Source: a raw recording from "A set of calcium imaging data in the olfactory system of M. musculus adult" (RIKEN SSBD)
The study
In vivo two-photon GCaMP imaging (Olympus FV1000) at several stages of the adult mouse olfactory system, comparing activity during nasal airflow (natural breathing, artificial sniffing or continuous flow) and during odors at several dilutions.

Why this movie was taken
It is one trial of a series pairing benzaldehyde or valeraldehyde (1:100) with periodic or continuous airflow. This trial is valeraldehyde 1:100 with continuous airflow in place of sniff pulses (inferred from file labels); the odor itself may be pulsed. A trial with the same caption exists. The tissue is olfactory bulb, mitral/tufted cells (dendrites in glomeruli, inferred); GCaMP variant not recorded. Both panels show the same 509 x 24 µm strip, 0.66 µm per pixel, enlarged 3x. Top: fluorescence, gray, fixed contrast. Bottom: dF/F against the 47-52 s mean, blurred 4 µm: black no change, red +30%, yellow +80%, white +150% or more, blue -25%, cyan -50%. 207 frames, 0.106 s apart, each the mean of 3 scans, covering 47.0-68.8 s of a 76 s recording. Stimulus times are not recorded; onset near 54 s is inferred from other sampled trials. No motion or bleaching correction; detector offset not subtracted.

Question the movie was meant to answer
Does fluorescence along the strip change around the odor period under continuous airflow, and if so where, when and in which direction?

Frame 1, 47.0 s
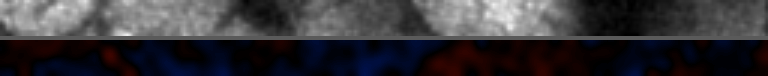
The strip crosses the glomerular layer of the olfactory bulb, where mitral and tufted cells probably carry the GCaMP and spread their apical dendrites into tufts. These tufts make up the rounded bright territories, perhaps five of them; the dark gaps between them are probably unlabelled periglomerular tissue or blood vessels. In the mouse, sensory axons expressing one odorant receptor type converge on each glomerulus and release glutamate onto the tufts. Calcium then enters through glutamate receptors and voltage-gated channels, while periglomerular and granule cells provide inhibition. Each glomerulus can therefore rise, fall or stay unchanged according to its receptor input and its inhibition.

Sniffing normally packages odor into pulses, and airflow alone can drive some sensory neurons mechanically. Here steady flow removes that rhythm, so the trial asks how valeraldehyde is represented without it.

At present the tufts are at rest or in ongoing low activity. The brightest glomerulus, right of centre, sits slightly above its 47-52 s mean and its neighbours to the left slightly below, all by much less than 30%. Because this frame belongs to the baseline itself, these differences could be spontaneous activity, noise or slight tissue movement. Resting brightness reflects indicator level and focus as well as calcium, so it does not rank the glomeruli by activity.

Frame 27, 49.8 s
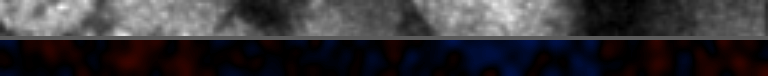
The glomeruli stay at their pre-odor level, with no lasting calcium rise or fall in any tuft. The brightest glomerulus, slightly above its mean at 47.0 s, is slightly below it by 49.8 s, while the two leftmost glomeruli drift weakly both ways. The earlier differences were therefore not stable states of particular glomeruli.

Much of the strip is faintly raised near 48.4 s and faintly lowered near 49.3 s. Weak shared input, such as residual breathing-related drive, could do this, but so could noise or a small focus shift, and no regular rhythm is evident. The sharpest reversal, up at 47.4 s and down at 48.0 s, lies at the edge of the dark gap between the second and third glomeruli. There, slight tissue movement is a likelier cause than calcium.

Mitral and tufted cells can fire spontaneously without a clear glomerular signal, so this is a steady baseline, not proof of silence.

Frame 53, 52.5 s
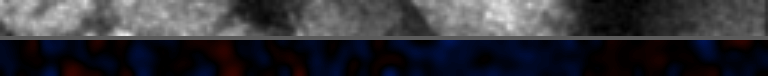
The glomeruli are still in their pre-odor state, and none holds a new calcium level under steady airflow. The third glomerulus comes closest to an event: its tuft is faintly raised from about 50.7 to 51.6 s, by well under 30%, and is back near its mean by 52.1 s. A second-long rise confined mostly to one glomerulus could be a brief spontaneous burst shared by its mitral and tufted cells and outlasted by the indicator's slow decay. It is barely above the flicker elsewhere, though, so this is only a guess.

The strongest change, at 52.1 s, again lies at the edge of the dark gap between the second and third glomeruli, where labelled tissue briefly extends into the gap and has withdrawn by 52.5 s. A small tissue shift explains this better than calcium entry, as at 47.4-48.0 s. The brightest glomerulus ends weakly below its mean, within its earlier fluctuations, so there is no sign of odor-evoked excitation or inhibition yet.

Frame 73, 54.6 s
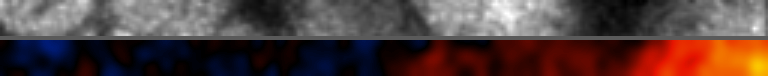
Odor-evoked excitation has probably begun, and it is strongly selective. The mitral and tufted tufts of the rightmost glomerulus are still at baseline at 54.4 s, stand about 20% above it at 54.5 s and reach roughly 35-65% across most of the territory by 54.6 s, while the three left glomeruli stay within their earlier flicker. Such a fast, glomerulus-wide rise fits sensory axons with a receptor sensitive to valeraldehyde releasing glutamate together, depolarizing the tufts and letting calcium in. The timing matches the inferred onset near 54 s, and other glomeruli keep their outlines, so tissue movement is an unlikely cause. Steady airflow evidently does not prevent a sharp onset.

The responding glomerulus was among the dimmest at rest, so resting brightness did not predict its response. A small bright spot within it is probably a dendritic branch or a tufted cell body.

The fourth, brightest glomerulus rises by less than 10%. That could be weaker receptor drive or out-of-focus fluorescence from active neighbours; one time point cannot decide. The first glomerulus is faintly low in one patch, but that patch was already low by 53 s, so no clear inhibition has appeared.

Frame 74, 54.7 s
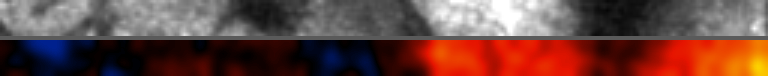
The fourth glomerulus has now joined the odor response, 0.1-0.2 s behind the rightmost. Its mitral and tufted dendrites go from under 10% to roughly 25-40% above baseline across nearly the whole territory. This settles the doubt at 54.6 s: out-of-focus light from the rightmost glomerulus cannot explain the rise, because the dark gap between the two gains only about a tenth as much light as either neighbour. Calcium is entering this glomerulus's own tufts, probably driven by a second set of sensory axons whose receptor also detects valeraldehyde.

The short delay could reflect a less sensitive receptor, later odor arrival at those sensory neurons, or early inhibition; the movie cannot separate these. Sensory axons in other work differ in latency from glomerulus to glomerulus by such amounts (PMC6597857). The rightmost glomerulus holds at about 35-65% without climbing further, so its fast rise may already be slowing.

Excitation stops sharply at the border with the third glomerulus, and the three left glomeruli remain within their earlier flicker. Two neighbours respond while the rest do not, and no clear inhibition has appeared.

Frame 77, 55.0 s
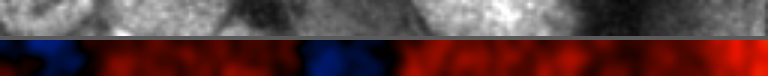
The first odor-evoked excitation is already fading in both glomeruli that led, so under steady flow the response begins as a brief transient, not a plateau. The rightmost glomerulus declines from 54.7 s to about 20%. The fourth peaks at 54.8 s at roughly 40% above baseline, then falls to about 15% by 55.0 s, keeping its lag. A drop this fast means that net calcium entry into the tufts has largely stopped, while pumps and exchangers clear what entered. It also makes indicator decay a weaker explanation for the second-long rise at 50.7-51.6 s.

Periglomerular feedback inhibition could cut the drive, as could sensory adaptation, reduced transmitter release or a brief odor pulse; this interval cannot separate them.

The second glomerulus has started to climb: its tufts pass about 5% at 54.8 s and 10% at 55.0 s while the other two fall, just beyond its earlier flicker. A slower or weaker excitation may be starting there. The third sinks about 5% below its mean, still close to flicker, possibly through lateral inhibition or reduced input. Their opposite signs argue against a strip-wide brightness loss.

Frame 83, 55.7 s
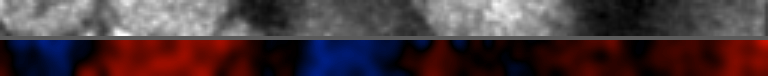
The fourth glomerulus fires a second burst, so its odor response is repeated rather than a single transient. Calcium in its tufts falls close to baseline by 55.1-55.3 s, climbs together across the territory to roughly 25% at 55.4-55.5 s, and is nearly gone by 55.7 s. The second peak is about two-thirds of the first, so the drive recovers only in part. Complete adaptation cannot have ended the first burst, but partial sensory adaptation, transmitter depletion or feedback inhibition would all fit the smaller second one.

The bursts lie about 0.65 s apart. Pulsed odor or rhythmic external tufted cell bursting shaped by periglomerular inhibition could explain this. Residual breathing drive is less likely, because no such rhythm was present before the odor response. The rightmost glomerulus, which led the first burst, rises only a few percent around 55.4 s, about a frame before the fourth's peak, and then sinks further, so it may be more adapted or inhibited.

The second glomerulus has climbed steadily to about 15%, now well beyond flicker, so a slower excitation is genuinely building there. The third settles about 8% below its mean, steadily enough to make modest lateral inhibition or reduced input plausible. The first stays faintly low in the same patch as before the odor, so its dip cannot be credited to the response.

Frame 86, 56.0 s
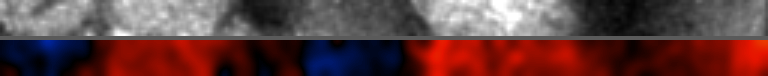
The fourth glomerulus starts a third burst, so the odor response now looks rhythmic despite the steady airflow. Its tufts sit near baseline until 55.8 s, then calcium rises across the territory to roughly 20% by 56.0 s, 0.5-0.6 s after the second peak. The strongest spot, at about 30%, lies at its border with the third glomerulus, where slight movement could add to the signal, but the interior rises too.

The labelled edge of the rightmost glomerulus climbs over the same interval, from about 15% to 27%, and again starts a frame earlier. This weakens the earlier suggestion that the repeat bursts are largely local. A shared drive, such as pulsed odor, is now more likely than independent external tufted cell bursting, although local circuits may shape each burst.

The second glomerulus instead holds a steady rise of about 15-20%, perhaps from weak, slow excitation. The third stays about 8% low without deepening during the burst, consistent with tonic lateral inhibition, reduced input or a small focus shift.

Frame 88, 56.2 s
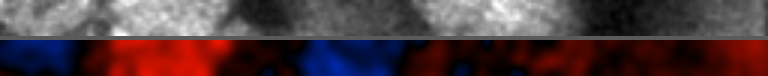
The second glomerulus is now the most active in the strip, and its timing differs from that of the rhythmic pair. Its tufts climb from about 18% to 24% above baseline between 56.0 and 56.2 s, while the fourth glomerulus ends its third burst, falling from about 20% to near baseline, and the rightmost drops to about 10%. Rising while the brighter neighbours fall, the second glomerulus cannot be borrowing their out-of-focus light. Its mitral and tufted dendrites are probably taking up calcium under slower, building excitation, perhaps from a third, less sensitive receptor or from delayed local circuitry. This strengthens the earlier hint of a genuine slow response there.

The third glomerulus lies about 9% below its mean, essentially where it has been since 55.6 s. Inhibition spreading from active glomeruli through periglomerular and short-axon cells could do this, but so could reduced glutamate input: in other mouse work, suppressed mitral and tufted calcium was nearly always matched by suppressed glutamate (PMC8059884). A small focus shift also remains possible. The first glomerulus keeps only the faint patch it had before the odor.

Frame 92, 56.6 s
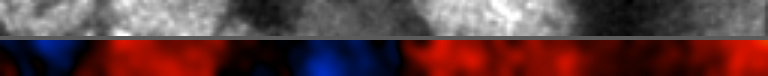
The rhythmic pair enters a fourth burst, again about 0.6 s after the last, so the odor response keeps a regular beat under nominally steady flow. Calcium in the fourth glomerulus drops just below baseline at 56.3 s, then rises across the territory to nearly 20% by 56.6 s. The rightmost is already climbing at 56.4 s, about one frame ahead, and its labelled edge reaches about 25%. This repeated lead strengthens the case for a shared rhythmic drive reaching the two glomeruli with different delays. Odor delivered in pulses is the likeliest source, since 0.6 s is also the artificial-sniff interval of this series and no such beat was present before the odor.

The second glomerulus peaks at about 28% at 56.3 s, in the fourth's trough, and falls to about 20% as the pair rises. Its excitation is therefore not simply slow and building: it may carry the same rhythm at a later phase. Later sensory input or inhibition-delayed firing could do this; in other work latencies differ widely between glomeruli, while most mitral and superficial tufted cells overlap in timing (PMC6597857). One cycle cannot establish it here.

The third glomerulus stays about 8% low throughout, consistent with tonic suppression or a small focus shift.

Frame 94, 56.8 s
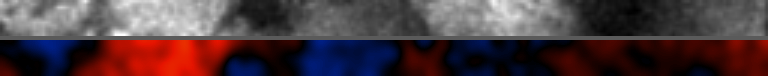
The second glomerulus repeats its late phase, strengthening the idea that it carries the same rhythm as the other two responders rather than a slow excitation alone. Its mitral and tufted tufts climb from about 20% to 26% above baseline between 56.6 and 56.8 s. Meanwhile the fourth glomerulus falls from nearly 20% to baseline or just below, and the rightmost falls to about 10%. The second glomerulus last peaked at 56.3 s, also as the fourth emptied. Delayed input from less sensitive receptors, or inhibition that postpones firing, could produce this lag; a peak at 56.8 s is not yet certain.

The fourth's peaks have shrunk from about 40% to 26%, 20% and 18% over four cycles. Since the second burst, however, the height of each rise above the trough before it has fallen much less, because the troughs themselves have sunk to or just below baseline. Mild adaptation or growing feedback inhibition could lower both, although the undershoot is close to flicker.

The third glomerulus stays about 8% low regardless of burst phase, so any suppression there is tonic; a focus shift remains possible.

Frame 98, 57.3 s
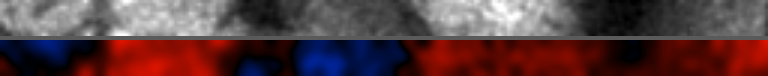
The second glomerulus completes another late-phase peak, so two cycles now support a shared rhythm on top of its sustained excitation. Calcium in its mitral and tufted tufts peaks at nearly 30% above baseline at about 57.0 s, 0.6-0.7 s after its last peak and again around the fourth glomerulus's trough, then eases to about 20% by 57.3 s.

The fourth dips about 5% below baseline across much of its territory at 56.9-57.0 s, then fires a fifth, weaker burst, reaching about 13% at 57.3 s. The rightmost is already climbing at 57.1 s, keeping its one-frame lead. The regular timing suggests that the rhythmic drive persists. The rise from trough to peak is still about 18%, so much of the fall in peak height comes from a sinking floor: a slow suppression seems to be building beneath the bursts, through sensory adaptation or accumulating inhibition. The second glomerulus does not sink in this way, so the decline is not uniform across the responders.

The third stays about 8% low whichever neighbour is active, still consistent with tonic suppression or a focus shift.

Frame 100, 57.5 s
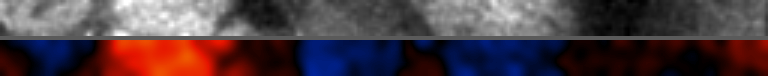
The second glomerulus fires its third late-phase burst, now the strongest so far, while the fourth falls below its resting level. Calcium in the second's mitral and tufted tufts climbs across the territory from about 20% to 34% above baseline by 57.5 s, so the lagged rhythm now holds for three cycles, though its spacing is less even than the fourth's. Its response is growing as the fourth's shrinks, which argues against a uniform loss of odor drive and favours glomerulus-specific gain, perhaps through recruitment of delayed mitral cell firing or release from inhibition.

The fourth glomerulus drops from 13% to about 7% below baseline, its broadest undershoot yet. Suppression of ongoing calcium entry between bursts is now more plausible, whether by inhibition or by a lull in sensory input. Labelled tissue beside the second-third gap also brightens slightly, so a little movement or out-of-focus light may contribute, though it would hardly lift the second's whole interior.

The rightmost eases to about 5-10%, and the third stays about 9% low.

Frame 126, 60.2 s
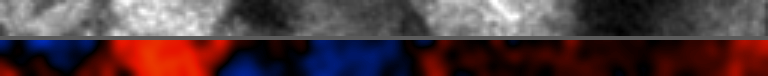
The odor response has settled into a sustained, divided state: the second glomerulus stays excited while the fourth keeps beating around its resting level. The fourth's mitral and tufted tufts fire five more bursts, at 57.8, 58.4, 59.0, 59.6 and 60.2 s, so the 0.6 s beat runs unbroken for ten cycles. Their peaks sink from about 10% to 4% above baseline while the troughs deepen to 10-11% below. Each burst still lifts calcium by roughly 15%, so the rhythmic drive persists on a floor that keeps falling, as sensory adaptation or accumulating inhibition would produce. The rightmost glomerulus beats in step, between about 5% and 14%.

The second's tufts stay about 25-36% above baseline and edge upward, reaching their highest level so far at 59.9 s. Maintained calcium implies continuing entry, from steady receptor input or recurrent excitation within the glomerulus. A ripple remains on it and tends to be highest when the fourth is low, so their opposition persists.

The beats fill whole territories and stop at their borders, while the tissue drifts only slowly, by about a micrometre, so breathing-linked movement is a poor explanation. The third's roughly 8% deficit persists regardless of phase, still consistent with tonic suppression.

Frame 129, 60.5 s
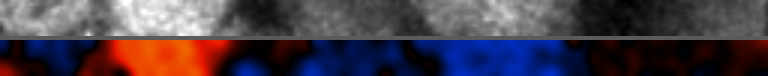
The fourth glomerulus makes its deepest undershoot so far, while the second reaches a new high, so their responses now split in direction. Calcium in the fourth's mitral and tufted tufts falls steadily from about 4% above baseline at 60.2 s to roughly 14% below it by 60.5 s across nearly the whole territory, too fast for bleaching. Losing odor drive alone should return the tufts only to rest. Falling below suggests that resting calcium entry is suppressed, by periglomerular or lateral inhibition or by a fall in ongoing sensory input.

The second climbs over the same 0.3 s from about 30% to nearly 40%, again in the fourth's trough, so its response had not fully levelled off by 60.2 s. The rightmost sinks close to baseline with the fourth.

The third stays about 7-10% low without following the fourth, which weakens a uniform focus shift as the cause. A bright branch in the fourth does blur, so local movement may add a little to its drop. So far this trough goes only slightly deeper than the last one, so it could still belong to the 0.6 s beat.

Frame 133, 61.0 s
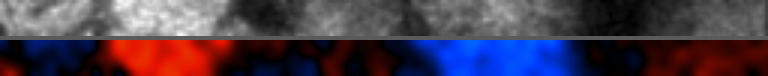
The fourth glomerulus stays suppressed instead of rebounding, so its undershoot is no longer just a trough of the 0.6 s beat. The next burst was due at about 60.8-60.9 s and never comes. Calcium in its mitral and tufted tufts falls steadily from about 14% below baseline to 25% below by 61.0 s, across the whole territory and with its borders in place. Ongoing calcium entry, probably from spontaneous or airflow-driven firing, is being shut down, either by sustained inhibition or by adapted, less active sensory axons.

Meanwhile the third glomerulus loses its long-standing deficit, reaching about 5% above baseline by 60.8 s and staying near it. Its recovery fits release from lateral inhibition or return of suppressed input, and its opposition to the fourth weakens a shared focus shift. The second peaks at about 40% at 60.7 s and declines to just under 30%, while the rightmost recovers to roughly 10%.

The lost beat, the third's recovery and the second's turn downward fall together within about 0.3 s, so they probably mark odor offset near 60.5 s, with the fourth showing an after-response. Stimulus times are unknown, and the second remains clearly excited.

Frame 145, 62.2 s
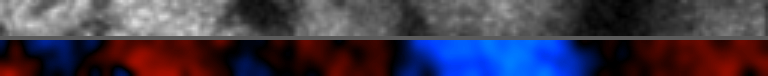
The odor response is probably ending: excitation drains from the second glomerulus while the fourth settles into lasting suppression. Calcium in the second's mitral and tufted tufts falls from about 29% to roughly 12% above baseline by 62.2 s, with no clear 0.6 s rebound. The fourth fell from about 40% to 15% in only 0.2 s after its first burst, so this slower decline is unlikely to be indicator decay alone. More likely, calcium entry is tapering as odor clears or local excitation winds down.

The fourth levels off nearly 30% below baseline and no longer beats. Breathing movement should outlast the odor, so loss of the rhythm makes movement a weaker explanation for the earlier bursts and favours odor-dependent drive. The suppression now outlasts the second's strong activity, so inhibition driven by that glomerulus alone is unlikely; persistent local inhibition or adapted, airflow-sensitive axons fit better.

The rightmost glomerulus fires once on its own: it climbs to about 20% at 61.3 s and is back near 10% within 0.3 s. The event spreads over the whole territory rather than the edge that beat during the odor, so it may be an off-response or a spontaneous burst. The third remains near baseline or a few percent above.

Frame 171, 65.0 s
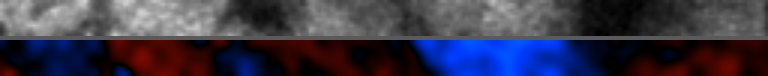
The fourth glomerulus holds its suppression and only begins to recover, so its mitral and tufted tufts have entered a lasting low-calcium state. They sit about 29% below baseline until 63.2 s and drift up to about 25% below by 65.0 s, more than four seconds after the undershoot began. Its sharp borders and neighbours that do not fall with it argue against bleaching or focus loss. Because the baseline probably included airflow-driven and spontaneous firing, the likeliest causes are adapted sensory axons, prolonged inhibition, or airflow that changed when the odor stopped; the movie cannot separate these.

The second glomerulus keeps draining slowly, from about 15% at 62.6 s to 8% at 65.0 s. A little residual excitation or lingering odor clearing from the nose could give such a tail.

The third, lowered throughout the odor, now sits mostly 5-10% above baseline and swells briefly to about 11-13% near 62.5, 63.2 and 64.1 s. These swells are several times its pre-odor flicker and fill the tuft, so weak rebound firing after suppression is plausible. The rightmost eases from about 10% to 6%, and no 0.6 s beat returns in any of the three odor responders.

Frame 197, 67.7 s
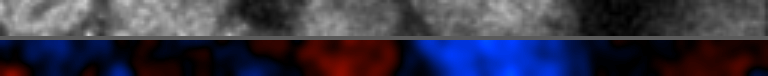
The fourth glomerulus is recovering slowly from its low-calcium state: its mitral and tufted tufts rise from about 25% below baseline at 65.0 s to about 19% below at 67.7 s, across the whole territory. Roughly a third of the lost signal has returned, yet the suppression has now lasted about seven seconds and persists while the other glomeruli sit close to rest. Inhibition that needs strong activity in those neighbours is therefore unlikely. Lasting loss of airflow-driven or spontaneous input that slowly returns, or inhibition maintained within the glomerulus, fits better, though the movie cannot separate them.

The third glomerulus rises weakly at 66.1-66.4 s and again at 67.7 s, by roughly 10%, and lies near baseline between. The later rise fills the tuft and stops at its borders, so small spontaneous bursts shared by its cells are plausible; each is three to four times its pre-odor flicker.

The second continues to fade, from 5-9% to near baseline at 67.7 s, a single low sample that cannot by itself establish full recovery. The rightmost stays about 5% raised, and the first keeps the faint low patch it has had since before the odor, so the strip has not fully returned to its pre-odor state.

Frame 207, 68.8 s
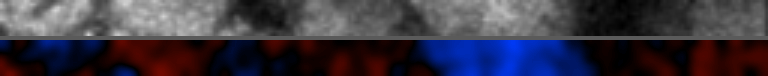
The fourth glomerulus ends the movie still suppressed, its mitral and tufted tufts about 16% below baseline roughly eight seconds after the undershoot began. Nearly half of the lost signal has returned, at about 2% per second, so recovery should take many seconds more. Such a slow return fits sensory input recovering from adaptation, or inhibition maintained within the glomerulus and gradually wearing off.

The second glomerulus returns to about 7% above baseline at 68.0-68.1 s, so its near-baseline level at 67.7 s was a momentary dip. It weakens to 1-3% at 68.3-68.5 s and strengthens again by 68.6-68.8 s. These swings barely exceed flicker, and no steady 0.6 s beat accompanies them, so they are probably small spontaneous changes in firing. The third loses its weak rise within 0.3 s and shows another near 68.7 s, as brief spontaneous bursts would; the rightmost stays weakly raised and the first faintly low.

Under steady airflow, then, fluorescence probably did follow the odor: rhythmic excitation in two glomeruli, sustained excitation with a late-phase ripple in a third, a weak decrease in another, and lasting suppression in one of the rhythmic pair afterward. Without stimulus times, linking each phase to odor remains an inference.

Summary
Sensory axons expressing the same odorant receptor type converge on a glomerulus and excite mitral and tufted cell tufts, where GCaMP probably reports calcium entry; local interneurons can oppose that entry. From 47.0 to 54.4 s, five glomerular territories only flickered around baseline. The rightmost glomerulus rose from 54.5 s to roughly 50%, and the fourth followed 0.1-0.2 s later, reaching about 40% at 54.8 s. Both faded within 0.3 s, then burst every 0.6 s, in step, for ten cycles until 60.2 s; the fourth's peaks sank to about 4% and its troughs to 11% below baseline. The second began to climb at about 54.8 s, held 25-40%, and carried a ripple opposite in phase to the fourth. The third stayed about 8% low. Near 60.5 s everything changed together: the beat stopped, the third recovered, the second began to decay to about 12% by 62.2 s, and the fourth fell to nearly 30% below baseline, recovering to about 16% below by 68.8 s. Inhibition, adaptation and changing sensory input could all shape these patterns.

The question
Yes: fluorescence clearly changes around the inferred odor period, and differently in each glomerulus. The rightmost and fourth rise at 54.5-54.8 s and then beat until 60.2 s. The second is raised from about 55 s and is highest near 60.7 s. The third is weakly lowered from about 55.2 to 60.6 s. The fourth is below baseline from 60.5 s to the end. The first shows only a faint low patch that began before the odor. The 47.0-54.4 s baseline shows nothing comparable. A repeat trial of the same condition gives the same sequence, with the same ten burst times within about 0.1 s, so these are reproducible responses. With periodic airflow the same odor gives the same broad pattern, but all five glomeruli already beat at 0.6 s before the odor; under continuous flow that beat is absent before and after it. Continuous flow therefore removes the airflow rhythm at rest, while the odor itself brings a rhythm back. Stimulus times are unrecorded and no odor-free trial was seen, so the link to valeraldehyde rests on timing and on the different response to benzaldehyde.

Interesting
1. After the odor the fourth glomerulus drops nearly 30% and recovers only about half in eight seconds. The drop recurs in the repeat and under periodic airflow, but after benzaldehyde under continuous flow the glomerulus is only about 10% low, so an airflow change at odor offset is an unlikely cause. Under periodic airflow it still beats with each sniff while suppressed, so it has not lost all airflow-driven input. Adapted sensory axons or inhibition within the glomerulus remain. Suppressed mitral and tufted calcium was nearly always matched by suppressed glutamate in other work (PMC8059884). I am confident of the drop but not its cause. Imaging glutamate and sensory axon terminals, and blocking GABA receptors locally, would separate these.

2. Bursts recur every 0.6 s despite steady airflow, but only during the odor. This matches the artificial-sniff interval and makes pulsed odor delivery the likeliest source; breathing or tissue movement should not switch on and off with the odor. I am confident of the beat, shown over ten cycles, and fairly confident of its odor dependence. Recording odor concentration at the nose, or changing the pulse rate, would test it.

3. The second glomerulus tends to peak in the fourth's troughs, on top of excitation that lasts longer. Later or less adapting sensory input, or inhibition-delayed firing, could explain this. I am moderately confident of the phase difference, which is weaker in the repeat trial. More trials, a concentration series, and separate imaging of sensory axons, mitral and tufted cells would help.

